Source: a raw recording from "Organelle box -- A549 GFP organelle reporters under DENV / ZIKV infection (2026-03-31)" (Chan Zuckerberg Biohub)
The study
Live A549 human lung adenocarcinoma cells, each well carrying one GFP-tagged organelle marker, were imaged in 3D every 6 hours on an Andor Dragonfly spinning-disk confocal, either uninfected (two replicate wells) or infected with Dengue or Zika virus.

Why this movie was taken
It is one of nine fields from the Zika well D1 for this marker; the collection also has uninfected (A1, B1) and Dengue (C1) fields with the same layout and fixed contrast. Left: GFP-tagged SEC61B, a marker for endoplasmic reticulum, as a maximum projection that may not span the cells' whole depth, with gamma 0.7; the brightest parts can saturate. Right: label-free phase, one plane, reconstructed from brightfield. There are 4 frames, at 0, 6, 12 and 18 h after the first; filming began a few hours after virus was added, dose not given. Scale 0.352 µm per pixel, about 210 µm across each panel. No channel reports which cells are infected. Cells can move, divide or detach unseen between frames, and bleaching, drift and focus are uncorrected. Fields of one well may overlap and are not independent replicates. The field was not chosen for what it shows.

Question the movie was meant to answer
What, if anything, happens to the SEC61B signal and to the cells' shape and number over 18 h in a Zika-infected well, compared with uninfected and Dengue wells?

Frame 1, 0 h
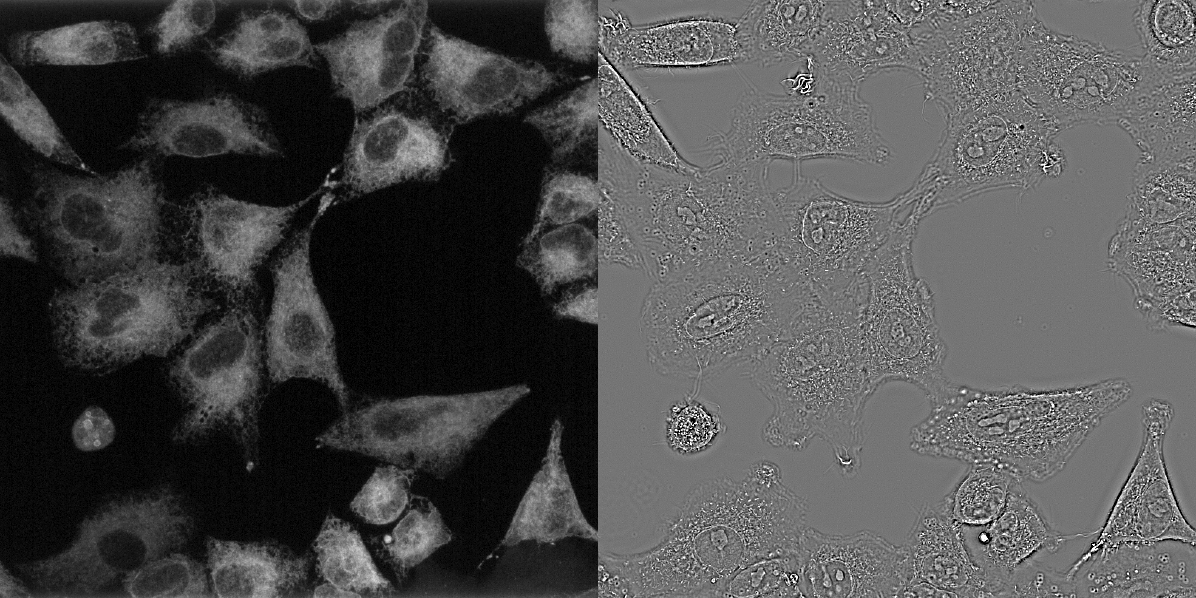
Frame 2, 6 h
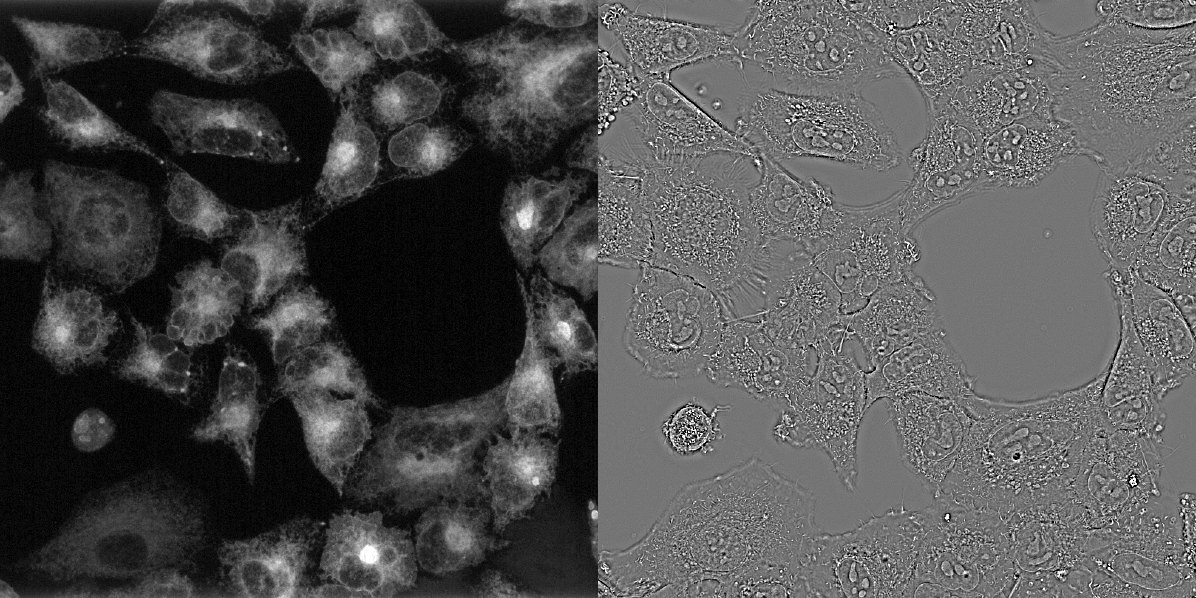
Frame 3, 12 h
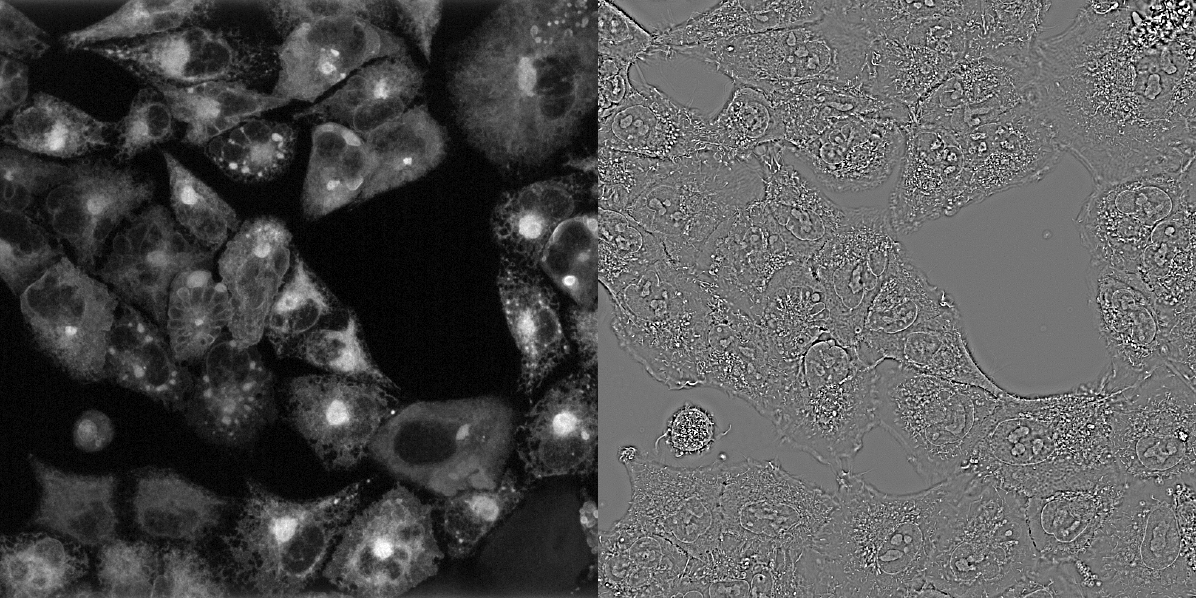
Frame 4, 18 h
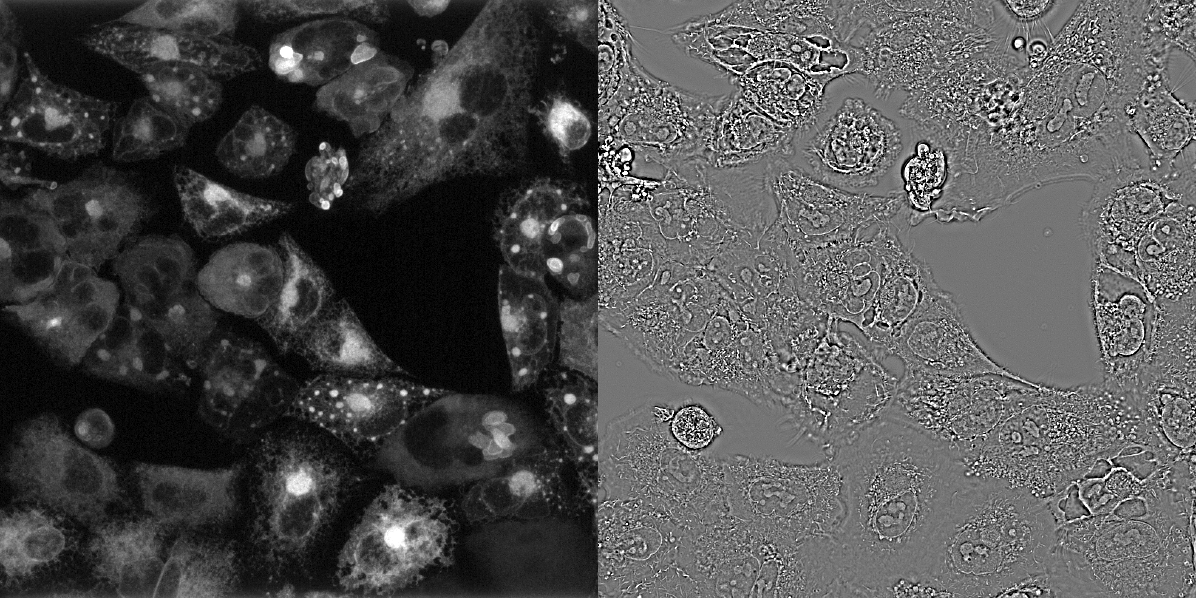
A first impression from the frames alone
One inclusion becomes a petal-like cluster of bright-rimmed lobes while the surrounding smooth signal looks dimmer. At 12 h this cell has one small inclusion, plus brighter smooth patches at its lower side that could be an overlapping neighbour. At 18 h it holds several joined, rim-bright lobes, and the rest of the cytoplasm appears dimmer. This suggests the dispersed reporter pool feeds the bodies, as in nucleated growth or membrane stacking. The flat, faceted lobes differ from the round globules in nearby cells and suggest ordered sheets or whorls. A new dark round space also lies beside the lobes. Viral convoluted membrane, reporter-driven stacked ER and aggregated reporter all remain possible.

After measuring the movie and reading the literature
Zika-well cell gathers ER marker into lobed bodies
In one cell of a Zika-treated well, pale patches and one small bright spot of an endoplasmic reticulum marker gave way to a compact cluster of brighter lobes within six hours while the rest of the cell dimmed, but a cell without such bodies dimmed about as much, so the lobes cannot be said to drain the rest.

First, what could not be shown. The claim that the dispersed reporter feeds the lobes needs summed 3D intensity; a maximum projection discards depth. The one control possible here went against it: of two cells without such bodies, one dimmed to 0.65-0.80 of its 12 h signal, like the index cell at 0.75-0.76 (rough masks). Stacked membrane and infection of this cell are also untested.

What is seen is this. At the lower edge of the gap, one smooth cell carries a cluster of joined lobes at 18 h. Its nucleus and nucleoli suggest that it is the cell seen at 12 h. Cytoplasm away from bodies fell about 22%, against 10% for the field's non-body signal. A dim bystander and the background were steady, so simple bleaching is unlikely. Among five other smooth cells, three dimmed clearly and two did not.

The first reader's sequence needs correction. At 12 h there was not only one inclusion but about 190 µm² of pale lobed patches, near the 186 µm² of the later cluster. Bodies became brighter rather than larger. The patches lay in organelle-poor cytoplasm, texture 26 against 42-55 elsewhere, yet the rest of that zone was not brighter than other cytoplasm. At 18 h the lobes were not clearly organelle-poor, which counts against a simple continuation of the patches. The rim is about 10% brighter than the interior in the one lobe measured, and the lobes look rounded rather than faceted.

Related cells occur in both other Zika fields and in neither uninfected field; the Dengue field mainly shows single perinuclear masses. Body area at 18 h was 4.0-6.2% in Zika, 2.8% in Dengue and 1.3-1.4% in uninfected fields. All Zika fields share one well.

I favour gathering of ER into compact bodies, with consolidation of existing patches, at about even odds. Projected blebs, reporter-driven stacking and an overlapping neighbour remain possible. Projection could have produced the overlapping petal outline, and overlap could raise its brightness; it could also alter the apparent cytoplasm.

No paper comes with the record. The nearest work opened shows Zika-induced ER clusters growing, merging and converging in live cells; others show a dense Sec61β crescent and GFP-Sec61β condensing into whorls under stress. Only the lobed, rim-bright form, in one cell, was not found in the passages read. Raw stacks, shorter intervals, NS3 or dsRNA labelling and electron microscopy would decide.

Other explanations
1. ER-rich blebs, bulges or fragments projected over the cell (about 20%). For: bright blebbing bodies in the same fields. Against: those have strong phase outlines, the lobes do not; one phase plane can miss blebs above it. The lack of clear organelle exclusion at 18 h fits lobes lying above the phase plane.
2. GFP-driven stacking or reporter aggregation (about 15%). For: known for GFP-tagged ER proteins (cited). Against: 0 of 2 uninfected fields with the same reporter show it; expression could change with infection.
3. Stress whorls (a form of the best explanation). For: GFP-Sec61β condenses before whorls emerge. Against: no concentric structure resolved.
4. An overlapping neighbour at 12 h, plus flattening or general dimming by 18 h (about 15%). For: maximum projection, 6 h gap, field -10%, body-free cell at 0.65-0.80. Against: hand-outlined cell area 1216 vs 1213 µm², no neighbour outline in phase.
Saturation or display scaling: unlikely for the lobes.

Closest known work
PMC10754076 (opened at passages), nearest: live super-resolution of ER in Zika-infected HeLa cells; the network becomes sparser, ER clusters grow, merge and move to the nucleus as replication compartments with NS proteins. Same: sparser ER, several patches giving way to a larger body. Different: cell, reporter, and no edge-bright lobed cluster in the passages read. Left as new: only the lobed, rim-bright form in one cell with smooth signal.
PMC7708840 (opened at passages): fixed U87 cells, Sec61β-GFP; Zika gives a dense perinuclear crescent with dsRNA. Not lobes.
PMC8026990 (opened at passages): live GFP-Sec61β condenses and whorls emerge under thapsigargin; no flavivirus in the passages read.
PMC8430881 (opened at passages): OSER bodies in plants, with GFP or monomeric GFP.
PMC9640912 (opened at passages): live dengue ER reporter, ER intensity rises; no lobed bodies in the passages read.
PMC2737311, PMC7804115 (search abstracts only): OSER formation.

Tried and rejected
Disc sampling of other cells was rejected because a check showed several discs outside the cytoplasm. A check replaced it, but its body masks also remove bright cytoplasm, so its ratios are rough. Background beside the cell at 18 h was contaminated and replaced. The first 18 h phase test had one valid placement; the disc version shows overlap. Averaged depth profile shows no hollow cluster. Searches on vacuolisation death and ER in blebs gave no closer match.

